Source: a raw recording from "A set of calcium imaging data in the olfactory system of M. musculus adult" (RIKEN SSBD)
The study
In vivo two-photon GCaMP imaging (Olympus FV1000) in adult mice, from sensory neurons in the nose to their axon terminals in olfactory bulb glomeruli and to mitral/tufted cells. The collection compares activity during nasal airflow (natural breathing, artificial sniffing or continuous flow) and during odors at several dilutions.

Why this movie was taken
One trial of a series, with benzaldehyde 1:2000 (inferred from the label 'bz2000'); another trial in the series used increased airflow. Glomeruli, probably mitral/tufted cell dendrites (inferred); GCaMP variant not recorded. Artificial sniffing, one cycle per 0.6 s (inferred). Both panels show the same 509 x 24 µm strip. Top: gray fluorescence, lightly smoothed. Bottom: dF/F against the mean of 36-41 s, 4 µm blur: black no change, red +30%, yellow +80%, white +150% or more, blue -25%, cyan -50%. 264 frames, 0.106 s apart, each the mean of 3 scans, cover 36.0-63.9 s of a 70 s recording. Stimulus times are not recorded; onset near 43 s is inferred from other trials, offset unknown. No motion or bleaching correction; detector offset not subtracted. No breathing trace.

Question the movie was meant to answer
Does glomerular calcium signal change during the odor trial, in which direction, where along the strip and when, and does it follow the sniff cycle?

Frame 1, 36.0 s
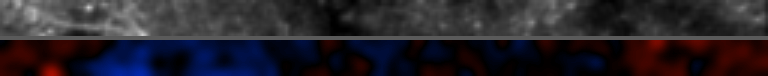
The strip crosses several glomeruli in the mouse olfactory bulb, balls of neuropil where axons of sensory neurons sharing one odorant receptor release glutamate onto mitral and tufted cell dendrites. GCaMP here probably sits in those dendrites, so its fluorescence follows calcium entering through glutamate receptors and voltage-gated channels as the tufts depolarize. Periglomerular and short-axon cells inhibit the same circuit, so an odor can push a glomerulus down as well as up. Each artificial sniff draws air over the nasal epithelium; other work shows that airflow alone can drive sensory neurons, partly through mechanosensitivity, giving the bulb a rhythm before any odor arrives [PMC7378796]. The trial asks how benzaldehyde changes that ongoing activity.

At this moment, about 7 s before the inferred odor onset, the tissue is at rest but not uniform. Textured neuropil is separated by darker gaps, probably glomerular borders or vessels. One broad territory beside the near-edge neuropil, marked by bright strands, lies about 8% below its own baseline mean, up to 15% in its strongest patches, while both ends of the strip lie about 5% above and the middle stays near zero. This may be glomeruli caught at different sniff phases, but slight tissue movement or photon noise could also contribute; one frame cannot show a rhythm.

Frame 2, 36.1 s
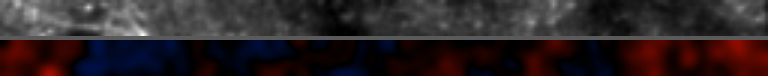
The neuropil drifts slightly upward along much of the strip, with no odor yet expected. The territory beside the brightest neuropil is still below its baseline mean, but the deficit is shallower and narrower. Its outer part has returned close to zero, scattered patches in the middle now sit just above baseline, and the far end is a little higher.

One frame is about a sixth of the inferred sniff cycle, long enough for GCaMP to begin reporting a new burst of calcium entry. Air drawn over the epithelium could therefore be starting to drive receptor axons and, through them, the tufts of several glomeruli together. That is a guess: the shift is small enough to be frame-to-frame flicker. Its shared direction over a wide area argues somewhat against pure photon noise, but not against slight tissue movement. Only a repeat about every 0.6 s would point to sniff-locked activity.

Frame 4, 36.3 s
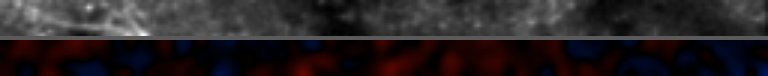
The glomeruli have just passed the crest of a shared upswing and some are already draining. At 36.2 s nearly the whole strip stood above baseline, with the near edge near 9%, the far end near 5%, and the bright-strand territory lifted from about 8% below baseline at the start to about 2% above. Now that territory is back near its baseline mean, the far end has fallen to around or slightly below it, and the middle keeps a few weak patches above.

The upward drift I suggested at 36.1 s therefore continued for one more frame before fading, which fits a brief airflow-driven burst of receptor input better than frame-to-frame flicker. The far end crested at about 36.1 s and the strand territory about 0.1 s later, so the tufts may not receive their input at the same moment. A fall of roughly 10% over 0.2 s is plausible for calcium clearance with a fast GCaMP, but this tissue is dim, so photon noise or slight movement may contribute. No sustained activation or suppression is visible, and less than one inferred sniff has passed.

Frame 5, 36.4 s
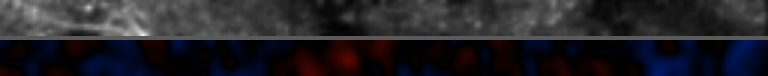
The glomeruli remain at pre-odor rest, but the far end of the strip has continued to fall. It was about 8% above baseline at 36.1 s, near baseline at 36.3 s, and is now about 4% below it, with patches near -10%. A smooth decline spread over about 0.3 s fits calcium being cleared from the tufts between sniffs, though this dim tissue still gives a noisy ratio.

The near-edge neuropil also slips, from slightly above baseline to near zero, and the bright-strand territory dips slightly below. A shared lull in airflow-driven receptor input could lower all three, but the tissue around the dark gap in the middle stays modestly above baseline. That gap is probably a border or vessel, where noise or slight movement easily mimics activity. Only a rebound at the far end within the next few frames would favor a sniff rhythm.

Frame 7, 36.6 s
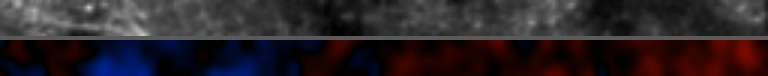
The glomeruli in the middle and far half of the strip now rise together, giving the rebound I said would favor a sniff rhythm. The far end climbs from about 4% below baseline at 36.4 s to about 8% above it, with patches to 15%. Receptor axons driven by a new puff of airflow would do this, releasing glutamate so that calcium enters the tufts.

The territory beside the near edge goes the other way, deepening again to about 8% below baseline, up to 14% in places. With the far end up and this territory down, the pattern resembles that of 36.0 s, about one inferred sniff earlier. The opposite phases could mean different input delays or inhibition from periglomerular and short-axon cells, but tissue pulsing in and out of focus could also do it, especially around the bright strands here. One repeat makes the rhythm plausible rather than established. The warm patch at the dark gap has faded, so it was probably noise.

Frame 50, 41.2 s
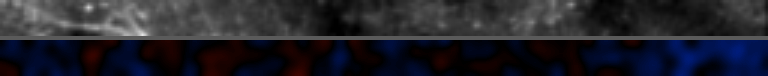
The glomeruli are still in pre-odor rest, but a steady rhythm runs through it. Over these 4.6 s the far end has burst about every 0.6 s, seven times between 37.3 and 40.9 s, with each cycle swinging by roughly 11%, and the bright-strand territory has swung by roughly 14% at the same pace. No territory has built up sustained calcium or been held down: the far end, about 8% above baseline at 36.6 s, is now about 6% below it, at the bottom of a cycle.

In the latest cycle most of the strip sat slightly low, then the far half and the near edge rose at about 40.9 s. The bright-strand territory followed roughly 0.1 s later, as the far end began to fall. This corrects my emphasis on opposite phases at 36.6 s: that territory lags by about a quarter cycle, which fits slower or later airflow-driven input to its tufts better than inhibition. The period matches the inferred sniff. Sideways jitter of the tissue shows no clear matching rhythm, but small focus shifts cannot be excluded without an airflow trace.

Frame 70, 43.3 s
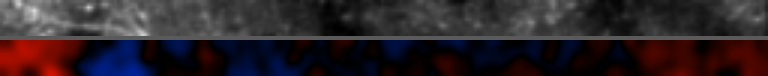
The glomerulus at the near edge now shows the largest calcium rise so far, about 17-20% above baseline, just after the inferred arrival of benzaldehyde. It climbed from around or slightly below zero in a single frame, and the rise is roughly twice its peak one sniff earlier, at 42.8 s. Odor adding to airflow-driven receptor input could do this, but one enlarged cycle could also be chance.

The rhythm itself is still running. At 42.8 s most of the near half was up; it faded over about 0.3 s while the far end sat low, then the far end rose at 43.2 s and the near edge followed 0.1 s later. The adjoining bright-strand territory is about 8% down, up to 14% in places, which fits the lag suggested at 41.2 s: its tufts are probably between bursts rather than odor-inhibited. The middle stays near zero. Breathing-linked focus shifts remain possible, and only larger or sustained near-edge rises would point to the odor.

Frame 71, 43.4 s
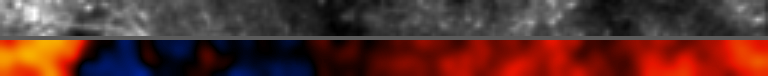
The glomeruli at the near edge and across the far half of the strip are now taking up calcium strongly, probably the first odor-driven burst. In about 0.1 s the near edge climbs from roughly 20% to 50-60% above baseline, and the far half goes from near zero or slightly positive to about 15-40%, highest toward the far end. Both exceed the 10-15% swings before odor, so chance enlargement of one cycle is now unlikely. Benzaldehyde probably recruits more receptor axons on this inhalation, and their glutamate opens receptors and calcium channels across the tufts; a pressure change at odor delivery could contribute.

The bright-strand territory stays low, by about 5% on average and 14% at most, with a sharp edge against its active neighbor, as expected if each glomerulus receives its own receptor's axons. Its next burst was due about now and has not come, which weakens the simple lag I proposed; weak input or lateral inhibition are alternatives, but its deficit is no deeper than before odor. The grey texture stays in place, arguing against a large focus shift.

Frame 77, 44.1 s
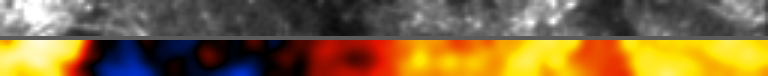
The benzaldehyde-responsive glomeruli complete their first large calcium burst. The near edge leads, passing roughly 80% above baseline by 43.5 s. The far half reaches a similar level about 0.1 s later, and both peak above 100% around 43.7-44.0 s. The far half then sags to about 60-100% while the near edge eases only slightly. A steep rise and slow fall fit a volley of receptor-axon glutamate, followed by slower calcium clearance and GCaMP unbinding. No second step is visible yet, though a full inferred sniff has passed, so later bursts may merge into a plateau.

The bright-strand territory stays patchily low, down to about 20%, through that whole cycle, so my simple lag idea fails for the odor response. Its tufts probably receive little benzaldehyde input; inhibition may be withholding their usual upswing, but the deficit has not deepened. The smaller rises in the dark gaps may include scattered light from active neighbors.

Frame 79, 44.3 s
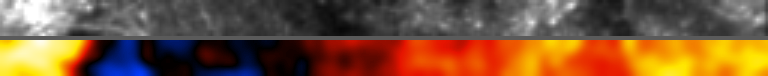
The benzaldehyde-responsive glomeruli now part ways. The inner part of the far half keeps losing calcium, the far end stops falling, and the near edge stays at about 100% or more above baseline. Over 0.2 s the inner neuropil drops from about 63% to 37%, while the far end falls from about 82% to 63% and then turns slightly upward, to about 68%, in the last frame. Inner receptor input has probably weakened, so calcium clearance and GCaMP unbinding outpace new entry. The near-edge tufts may still be receiving glutamate, or a strongly loaded indicator may be hiding a decline. Such different decays argue against one shared focus shift.

The far-end trough falls at about 44.2 s, two sniff periods after the trough at 43.0 s. The small upturn is therefore where a second sniff-driven burst should begin, riding on the falling tail of the first, but one frame cannot confirm it. The dark gap fades along with its active neighbor, consistent with scattered light. The bright-strand territory remains low, by about 9% on average and 20-25% at its strands.

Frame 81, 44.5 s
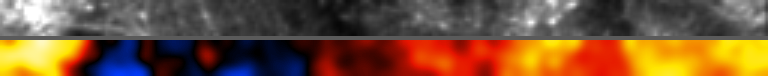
The far-end glomerular tissue now takes a second burst of calcium, riding on the tail of the first. It climbs from about 63% above baseline at 44.2 s to about 79% at 44.4 s, then slips to about 71%; the outer part of the far half shows a smaller crest at the same time. The rise is at least as large as a whole pre-odor swing, and its crest comes about 0.5 s after the first one, within a frame of the expected sniff spacing. This supports separate sniff-paced volleys of receptor glutamate, although one repeat does not prove locking. The inner part of the far half shows no such crest and keeps draining, to roughly 30%, so it probably receives less input on this sniff. The near edge begins a slow decline, from about 105% to about 90%.

The neuropil between the bright strands and the middle gap drifts to patches about 10% low, and the gap itself dims to roughly 10% above baseline, probably as scattered light wanes. The deficit beside the near edge is slightly deeper at the strands. Lateral inhibition is possible, but a loss of that territory's own receptor input would look the same.

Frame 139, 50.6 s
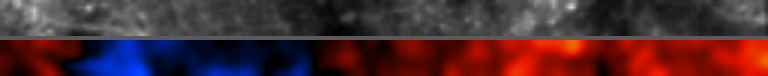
The benzaldehyde-responsive glomeruli have lost most of their first calcium load, and what remains is rhythmic. The far half settled by about 45 s into regular bursts about 0.6 s apart, swinging by roughly 28% at the far end from a raised floor to peaks that slip only from about 50-57% to 43%. The near edge instead declined steadily, from about 90% to 10-20% above baseline. Because far-end bursts persist, the odor is probably still arriving. Receptor adaptation, which other work finds underlies glomerular habituation to a long odor pulse [PMC4585128], or growing inhibition could explain the near-edge decline.

In the last half second the near edge peaked at about 50.2 s, when the far half was lowest; the far half then peaked near 50.4 s. That is a lead of 0.2 s, or equally a lag of 0.4 s on the previous far-half burst.

The bright-strand territory has sunk to about 16% below baseline, 20-27% at the strands, and its own 0.6 s bursts, about 14% before odor, are almost gone. Lost receptor input or inhibition would both do this. Fine processes here lit up by about 20% at 44.5-47.5 s, then faded, from one cell's activity or a slight shift. The strands dim but keep their arrangement, so gross focus loss is unlikely; bleaching or small drift may add.

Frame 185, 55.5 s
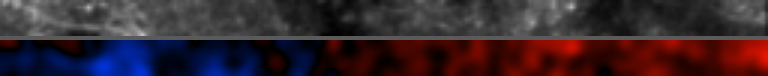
The near-edge glomerulus has lost its net odor response, while the far half still holds extra calcium that each burst rides on. Far-end bursts have continued every 0.6 s through this interval, with peaks drifting only from about 47% to 33%. Within the latest cycle the near edge ranges only from about 10% above baseline to about 3% below. The far end climbs in about two frames from a trough near 13% to about 33%, then drains over roughly 0.3 s back to 13%. This swing is still nearly twice the pre-odor one, so benzaldehyde keeps both the floor and the bursts raised, as expected if receptor axons are still recruited on every inhalation.

The near edge again peaks 0.1-0.2 s before the far half, the order seen near 50.3 s. That repeat supports sniff-paced input with territory-specific timing, although with a 0.6 s cycle the near edge could equally be described as trailing the previous far-half burst.

The bright-strand territory stays about 13-16% low, near 20% at the strands and almost without bursts, no deeper despite its neighbor's decline. Inhibition tied to near-edge activity now looks less likely; other inhibition, lost receptor input or focus drift remains possible.

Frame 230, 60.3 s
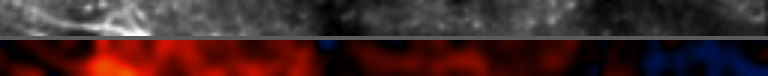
The odor-driven state ends early in this interval, and the bright-strand glomerulus comes out of suppression. The far half's last large burst was at about 55.2 s. The burst due near 55.8 s barely appears, and the far end drops within 0.4 s to baseline and then about 6-10% below, before returning to swings around zero. The near edge undershoots further, to about 15% below baseline at 55.8-57 s, and recovers over about 3 s. Benzaldehyde drive has probably ended, leaving adapted receptors or tufts below their resting activity.

The bright-strand territory and the neuropil as far as the middle gap begin to recover at about 55.9 s. Their 0.6 s bursts return at 56.6 s and grow step by step, peaking about 3%, 8%, 11%, 14% and 19% above baseline and now about 26%, with up to 45% at the strands. So recovery is quick but the overshoot builds over 4 s, as rebound excitability or returning airflow-driven input would allow. The far half peaks about 0.15 s before this territory, the order seen at 41.2 s, so the pre-odor rhythm is restored. Recovery rules out bleaching as the main cause of the deficit and favors reversible loss of input or inhibition, but returning focus could also brighten these strands.

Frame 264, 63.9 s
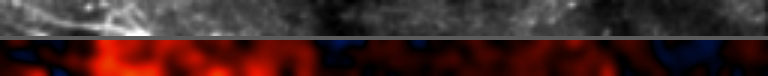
The bright-strand glomerulus and its neuropil out to the middle gap still burst above rest 3.6 s later, so their post-odor gain is not a brief overshoot. In this last cycle calcium drains from about 26% above baseline, up to 45% at the strands, to near zero over about 0.3 s, then climbs back in about 0.2 s. Bursts have stayed at 16-30% since 60 s, so the growth has levelled off. Before odor this territory fell about 8% low between bursts. Its floor is now higher and its swing about half as large again, probably because inhibition has lifted, receptor input is stronger, or its tufts remain more excitable. The elevation ends at the same sharp borders, favoring a territory-specific change over uniform drift, though local focus shifts remain possible.

The far half swings from about 5% low to 8-10% high, close to its pre-odor range, and again peaks about 0.15-0.2 s before the bright-strand territory. The near edge stays weak, within 10% of baseline. The trial thus shows odor-driven activation at the near edge and far half, loss of bursting then rebound between them, and a 0.6 s rhythm probably paced by sniffing, though unproven without an airflow trace.

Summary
Receptor axons drive glomerular tufts with glutamate on each inhalation, and local interneurons can hold tufts down. Before odor, far-end and bright-strand GCaMP swung by 11-14% every 0.60 s, the strands about 0.15 s later. At 43.3-43.4 s, the near edge and far half took up calcium abruptly, reaching about 95-115% above baseline at 43.8-43.9 s. The bright-strand glomerulus between them missed its next burst, almost stopped bursting, and sank to about 16% below baseline by 49-51 s.

The near edge fell to about 20% by 49 s and lost nearly all its gain by 55.5 s. The far end instead kept bursting every 0.6 s until 55.2 s, with swings of about 28%, more than twice those before odor. It then returned to baseline within about 0.5 s, and the near edge undershot to about 15% below, recovering over about 3 s. Odor drive probably ended then. The bright-strand territory began recovering at 55.9 s, and its bursts grew over about 4 s to 26-30% above rest.

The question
The movie answers most of it. Calcium rises at the near edge and far half (43.3-55.2 s) and falls in the bright-strand territory, where bursts nearly vanish; stimulus times remain inferred. The far end shows 20 peaks from 43.8 to 55.2 s, 0.60 s apart on average, and the same clock runs before and after odor, so activity almost certainly follows the sniff cycle. Sideways tissue shifts show no clear matching rhythm before or during odor, but small axial pulsation is untested, and absolute phase needs an airflow trace. In the companion trial with increased airflow on the same strip, near-edge and far-half peaks rose only to about 25-30% and the bright-strand bursts continued. So airflow or delivery pressure alone is unlikely to explain the large rise or the lost bursts here, though one trial of each is thin evidence.

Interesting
1. The bright-strand territory loses its bursts during odor and afterward bursts above rest. Lateral inhibition with rebound is one reading. Another is that benzaldehyde reduces this glomerulus's own receptor input: dual imaging elsewhere found that suppressive mitral/tufted calcium responses nearly always came with suppressed glutamate input [PMC8059884]. Confidence is fairly high that bursting stops, because the strands keep their arrangement, but low in the cause; small focus shifts could add to the slow dimming. Test: image glutamate and calcium together, with a calcium-independent reference dye.

2. The near edge adapts almost completely and undershoots after odor, while the far end keeps bursting. Their receptors may differ in benzaldehyde affinity or adaptation, or their tufts in inhibition. Confidence is high in the difference, low in its cause. Test: image receptor axon terminals in the same glomeruli across concentrations.

3. Territories keep a fixed order: the far half leads the bright strands by about 0.15 s before and after odor, and throughout the airflow trial. During odor the near edge peaks about 0.2 s before the far half, which could equally be 0.4 s after it, whereas in the airflow trial the two are in step. Far-end bursts also come about 0.05 s earlier during odor, and not during increased airflow, so odor may shift timing while airflow mainly changes size. Confidence is high for the strand lag and low for the far-end shift, which is only half a frame and could reflect a changed burst shape. Test: faster line scans with recorded airflow at several sniff rates and odor doses.

